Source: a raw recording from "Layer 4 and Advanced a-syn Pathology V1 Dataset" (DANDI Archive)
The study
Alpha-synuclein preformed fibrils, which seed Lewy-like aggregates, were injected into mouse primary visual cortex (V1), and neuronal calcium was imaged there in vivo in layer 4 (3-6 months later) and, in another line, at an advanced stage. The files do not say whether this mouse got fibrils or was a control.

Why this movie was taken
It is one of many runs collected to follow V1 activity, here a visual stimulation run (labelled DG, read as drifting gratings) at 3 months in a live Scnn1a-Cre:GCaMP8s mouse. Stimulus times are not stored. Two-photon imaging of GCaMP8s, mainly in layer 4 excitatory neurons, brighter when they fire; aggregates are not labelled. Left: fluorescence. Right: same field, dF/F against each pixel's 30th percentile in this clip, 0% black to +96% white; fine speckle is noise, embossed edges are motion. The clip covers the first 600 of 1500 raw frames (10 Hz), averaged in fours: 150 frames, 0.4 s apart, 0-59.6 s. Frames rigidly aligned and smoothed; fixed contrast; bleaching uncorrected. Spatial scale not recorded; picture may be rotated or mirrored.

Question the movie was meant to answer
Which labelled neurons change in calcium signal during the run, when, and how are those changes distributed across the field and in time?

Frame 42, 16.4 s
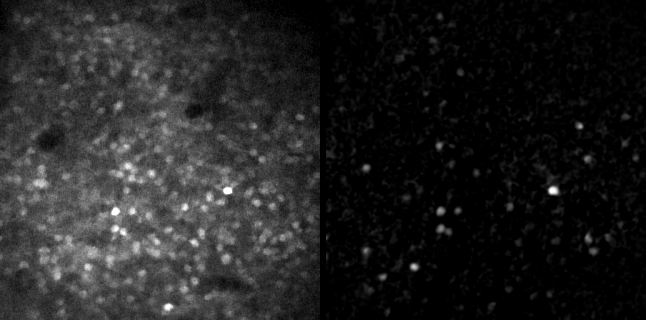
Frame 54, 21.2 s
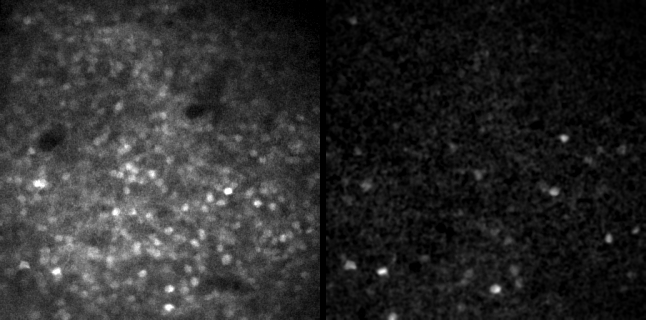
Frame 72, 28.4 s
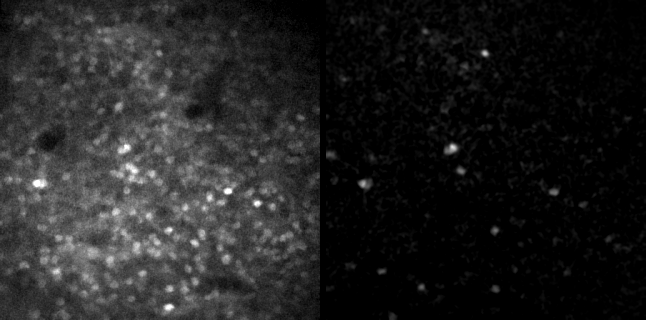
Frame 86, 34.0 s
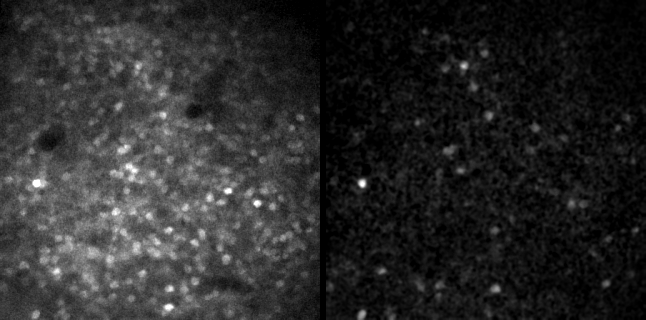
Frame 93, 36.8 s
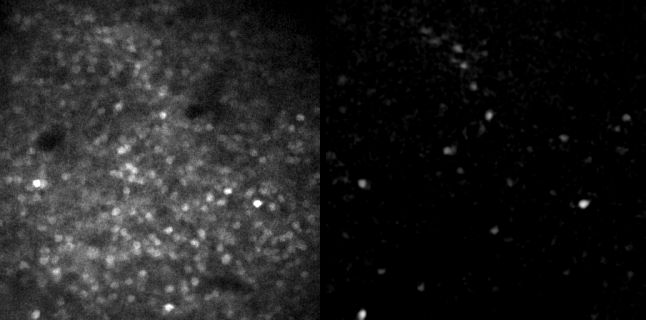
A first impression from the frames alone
Neuropil lows and joint cell onsets recur about every 4 s, a possible hidden stimulus clock. Seen: neuropil is low near 17, 20.4, 25.2, 28.4-29.2, 33.2, 36.8-37.2, 40.4-41.6, 45.2, 48.8-49.6, 52.8-53.2 and 56.4-58.0 s, mostly about 4 s apart. The clearest joint onsets (13.2, 46.0, about 50.0, about 54.4 and about 58.4 s) also lie close to multiples of 4.1-4.2 s, although different cells take part. The notes treat these swings as irregular. Inference: the population may follow a grating cycle, with different subsets answering different orientations, so stimulus timing might be recoverable from the movie itself. A slow internal rhythm, such as arousal or a lightly anaesthetised state, is an alternative. Caution: these times were picked after the fact, and there are extra lows (51.2 and 54.8 s) that do not fit.

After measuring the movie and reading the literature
A hidden 4-second rhythm in visual cortex
In all four grating-labelled recordings checked, the diffuse glow of mouse visual cortex rises and falls about every 4.0 seconds, and in three of them a minority of cells keep their own repeatable timing within that cycle, so the unsaved stimulus timing can probably be read from the movie, although no stimulus record was available to prove it.

Layer 4 of mouse visual cortex brightens and dims together in this run. The first reader suspected a 4.1-4.2 s clock from times picked by eye. The rhythm is there, nearer 4.0 s: neuropil peaks at 0.250 Hz, with a harmonic and autocorrelation peaks at each multiple of 4 s; 4.2% amplitude, p=0.0004, weaker in the first 20 s. Ten of the reader's 11 lows lie within 0.5 s of a 4.0 s grid; of 17 automatic lows, 14 fall where the other clip half predicts. Extra lows exist, so the beat rides on irregular activity.

What was not tested comes first: no stimulus times, protocol, same-session dark run or full 1500-frame recording was available. The rhythm is seen; the stimulus as its cause is inferred.

It repeats in 4 of 4 grating-labelled movies from three mice (p from 0.0004 to 0.017). Neither of two spontaneous movies is significant, but 162, from the same mouse, has a bump near 0.257 Hz (p=0.11). Held-out lows are predicted in 47 of 60 grating cases and 17 of 37 spontaneous; joint events fall in the rising half-cycle in 19 of 21 and 24 of 36. With neuropil removed, 111, 125 and 119 of 300 cells keep phase between halves in 146, 147 and 381, against about 75 expected and more than at any of 68 other frequencies. The excess is 36-52 cells, a minority. Movie 233 (85), and the spontaneous movies (74, 64), do not pass. Single-cell onsets after neuropil subtraction are significant only in 381, so joint onsets partly reflect shared neuropil.

Processing is an unlikely source. Ten averaged frames make 4 s, so a coding cycle was considered; it should hold in every clip at one clip phase, but 949 lacks it and phases differ. Rigid alignment and motion regression leave the rhythm. The 60 s excerpt limits frequency resolution to about 0.017 Hz, so 4.0 s is approximate, and breathing or heartbeat aliased by 10 Hz sampling is untested but would need the same frequency in three mice.

A display cycle explains this most simply. An internal rhythm remains the main rival. Different subsets for different orientations was not established: a 32 s repeat appears in 1 of 4 grating runs. 

Nearest known is PMC5519560, reliable grating-driven neuropil in layer 2/3; layer 4 responses are in PMC6971207. No source paper was found (a check gives no period). What is left is practical: an unrecorded stimulus period probably recoverable from public movies. Nothing here bears on alpha-synuclein.

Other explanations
1. Internal rhythm (arousal, light anaesthesia), about 0.11 as main cause. For: the 0.25 Hz bump in spontaneous 162 (2.6%); large irregular slow swings. Against: 162 p=0.11, phase moves from 3.4 to 1.84 s in the last third, lows predicted 7 of 18, cells at chance, 74 of 300; three mice would need one period. No arousal or dark-run record exists, so it is not excluded.
2. Laser, detector or display-light modulation, about 0.02-0.03. For: relative amplitude is nearly uniform across 146 (3.5-4.8%) and 147. Against: the darkest 0.5% of pixels swing 1.6 units against 7.5 in mid-bright tissue, which excludes a uniform additive leak but not multiplicative gain; gain alone does not give cells with distinct repeatable phases after neuropil removal, and in 233 relative amplitude rises with brightness, 2.2 to 3.1%.
3. Motion or focus, about 0.01. Regression on in-plane motion leaves 4.26, 4.32, 6.75, 2.29% of 4.21, 4.20, 7.21, 2.50% in the DG runs. For: dy in 146 and dx in 381 rank second at 0.25 Hz, and the image-contrast measure follows neuropil (r=-0.81), expected if diffuse light rises. Axial motion is untested.
4. Chance or selection: below 0.01 for the neuropil rhythm, but the reader's 4.1-4.2 s onset period is selected and not upheld.
5. Averaging, excerpting or coding: below 0.01 (see full report).

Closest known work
PMC5519560 (opened in passages), nearest: in layer 2/3 of mouse V1, neuropil (OGB, GCaMP6s) answers drifting gratings more strongly and reliably than somata and is spatially coherent. Same: shared grating-driven neuropil with looser somata. Differs: layer 2/3, known stimulus times (0.5-0.6 s on, 1.5 s gap).
PMC6971207 (opened in passages): layer 4 cells (Scnn1a-Cre) and neuropil respond to phase-reversing gratings; drifting gratings 3 s on, 5 s gray for tuning. Differs: GCaMP6f endoscope, known times.
PMC8643497 (opened in passages): cortical activity of awake mice after striatal fibril seeding. Differs: site and question; no grating protocol in the passages read.
PMC12990355 (not opened, abstract): periodic stimulation and Fourier analysis for intrinsic maps; known period.
Left as new: only that an unrecorded cycle of about 4.0 s can be estimated from these public movies, and that layer 4 cells keep phase in 3 of 4 of them.

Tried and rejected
Ratio of cell to local neuropil: onsets not locked at 4 s in any DG run (146 R=0.09, p=0.79); it creates false rises when neuropil falls, so subtraction was used, which weakens but does not fully restore locking. Subtracting the folded 4 s mean made 4k lags negative in all movies by construction; discarded. Recurrence-period scan after neuropil regression: best 4.0 s in 147 and 381, but 6.0 s in 146 (0.035 against 0.027 at 4.0) and 6.4 s in 233. Best onset period in 147 raw is 2.75 s. Split-half coherence in 381 is slightly higher at 0.14 Hz (0.31) than at 0.25 Hz (0.29), and in 233 highest at 0.30 Hz. Cells peaking at 0.25 Hz: 33, 38, 25, 11 of 300 in DG and 11, 2 of 300 in spontaneous, so 233 equals 162. Similarity five cycles apart was nominally significant in spontaneous 162 too; not used.

